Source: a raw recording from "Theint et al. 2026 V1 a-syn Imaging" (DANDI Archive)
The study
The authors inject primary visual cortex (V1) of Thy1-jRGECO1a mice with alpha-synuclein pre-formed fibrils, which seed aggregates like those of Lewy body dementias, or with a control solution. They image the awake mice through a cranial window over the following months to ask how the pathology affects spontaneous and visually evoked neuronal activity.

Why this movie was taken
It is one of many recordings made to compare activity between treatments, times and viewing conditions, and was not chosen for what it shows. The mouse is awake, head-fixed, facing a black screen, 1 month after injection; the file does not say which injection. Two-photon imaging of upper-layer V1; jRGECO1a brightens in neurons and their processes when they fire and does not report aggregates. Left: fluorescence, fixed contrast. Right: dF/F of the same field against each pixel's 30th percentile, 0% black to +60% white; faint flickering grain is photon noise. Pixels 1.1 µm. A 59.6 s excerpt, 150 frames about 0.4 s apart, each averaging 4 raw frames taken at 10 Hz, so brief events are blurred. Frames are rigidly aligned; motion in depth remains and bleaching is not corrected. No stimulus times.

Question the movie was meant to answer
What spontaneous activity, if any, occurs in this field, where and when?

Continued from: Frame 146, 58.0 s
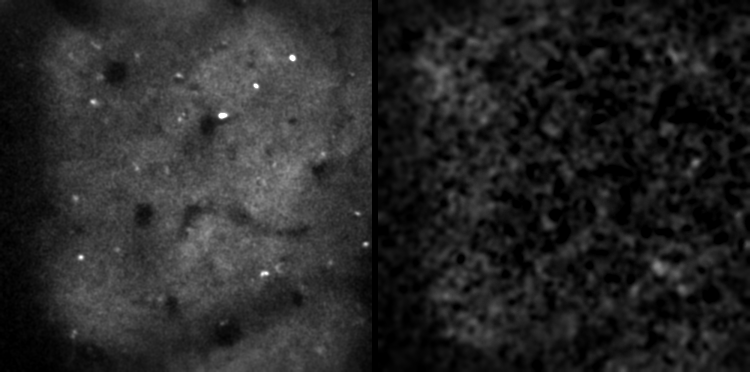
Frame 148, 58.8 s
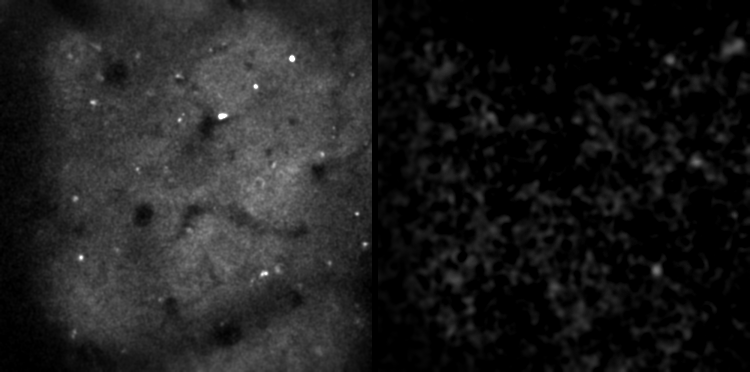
The soma beside the bright lower punctum did start another burst, so it passes the persistence test. Its jRGECO1a signal climbs from about 25% at 58.0 s to over 50% at 58.4 s, when it also fills in as a rounded profile in raw fluorescence while the punctum changes little, and it is near 20% in the same place by 58.8 s. A brief burst followed by clearance fits, and the fall is within the speed of the sensor.

The profile beside the right-hand vessel follows the same course, strengthening to about 30% at 58.4 s and fading by 58.8 s, and the spot near the large vessel rises weakly at 58.4 s too. These sites also fired together near 41 s, so shared input is more likely than I allowed, though the punctum beside the right-hand site leaves some displacement possible.

The neuropil stays about 5% above baseline at 58.4 s and is at baseline by 58.8 s. The plane has not returned to where it was before 58.0 s, so its return does not explain the fall, and weak shared input remains plausible. A mid-field spot at 58.4 s is seen in one frame, and a patch near the upper right corner appears at 58.8 s; both stay uncalled.

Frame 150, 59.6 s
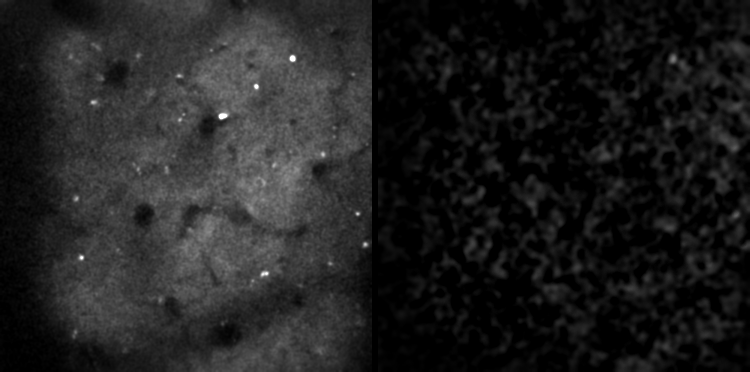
The active sites have cleared their calcium, and the excerpt ends with the tissue near baseline. The soma beside the bright lower punctum is at background by 59.2 s and stays there, and its rounded outline is lost from raw fluorescence. The profile beside the right-hand vessel disappears in the same frame. Both losses fit the end of brief bursts.

The upper right corner patch is dimmer at 59.2 s and gone by 59.6 s. A graded fall suits a decaying transient, but two frames cannot establish one. The spot on the upper right punctum probably reflects displacement, and the slightly denser grain on the right at 59.6 s is within earlier fluctuations.

Over the minute, this plane shows two kinds of activity. A few small profiles fire sparsely and irregularly, most reliably beside the lower punctum. Twice, from 10.8 to about 15 s and from 40.8 to 44.8 s, the neuropil of the whole field also rises in two waves, probably through input shared by many dendrites and axons, with slight movement mixed in. This mouse's treatment is unknown, so the pattern cannot be tied to synuclein pathology.

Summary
Upper-layer V1 neurons admit calcium when they fire, and jRGECO1a brightens until that calcium is cleared. Here, blended dendrites and axons form a neuropil that was mostly near baseline but rose across the whole field in two episodes, while a few small, probably neuronal, profiles fired locally throughout.

The most active profile, beside the bright lower punctum, had strong events from about 17 to 20.4 s and 39.2 to 43.2 s, each reaching the 60% dF/F ceiling, and shorter or weaker ones near 10.8, 24.4, 30.4, 49.2, 53.6 and 58.4 s. A second site, beside the right-hand vessel, rose near 12.8, 23.2, 41.2 and 58.4 s. A third, above the central vessel, fired around 16, 28.4, 43.6 and 47.2 s, and one near the right edge around 16, 28.4 and 38 s.

The neuropil episodes each came in two waves: about 15% at 10.8 s and 12% at 13.6 s, then about 15% at 41.2 s and 10% at 43.6 s, returning to baseline near 16 and 45 s. By 59.6 s the tissue was near baseline.

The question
Yes: spontaneous activity occurs, in two forms. Local firing is sparse and irregular. The best evidence is beside the bright lower punctum, where the 19.2, 24.8, 39.6 to 42.8 and 53.2 to 54.4 s frames show a signal that repeats in place while its surroundings change differently; the 40.8 s frame above shows one such event.

The broad rises are probably neuronal too. The bright puncta, likely unresponsive sensor, did not brighten with the neuropil, the central vessel kept its outline, and each wave lasted well beyond one frame. The tissue did shift slightly at these times, by less than 1 µm sideways, so some contribution from movement in depth cannot be excluded. Smaller rises of 6 to 7% near 4.8, 27.2 and 58.0 s are less certain. Single spikes could be missed. With the treatment unknown, nothing here shows an effect of synuclein.

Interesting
1. The profile beside the lower punctum produced events from under two seconds to about four, at irregular intervals. The sensor's half-decay in V1 of anesthetized Thy1 mice is only 110 to 180 ms [PMC6181368], so the long events probably reflect sustained spiking. I am confident of the recurrence, less so of the spike patterns. Faster imaging with cell-attached recording could test this.

2. Sites may share input. The profiles near the large vessel, beside the right-hand vessel and near the top edge tended to brighten with the neuropil. Separately, three sites (beside the lower punctum, above the central vessel and near the right edge) brightened together at 16.0 s and by 28.8 s with little neuropil rise; random time shifts gave two such coincidences about 5% of the time, so confidence is low. Running or arousal could drive the broad episodes, although in darkness only about 28% of V1 excitatory neurons responded to running [PMC5030095]. Longer recordings with pupil, running and depth tracking would separate these.

3. The profiles beside the lower punctum and above the central vessel looked like rings about 9 to 10 µm across, with darker centres. They are probably small somata with sensor-poor nuclei; dendrites in cross-section are less likely at this size. A fine depth stack would confirm this, and post hoc staining would identify the cell type.

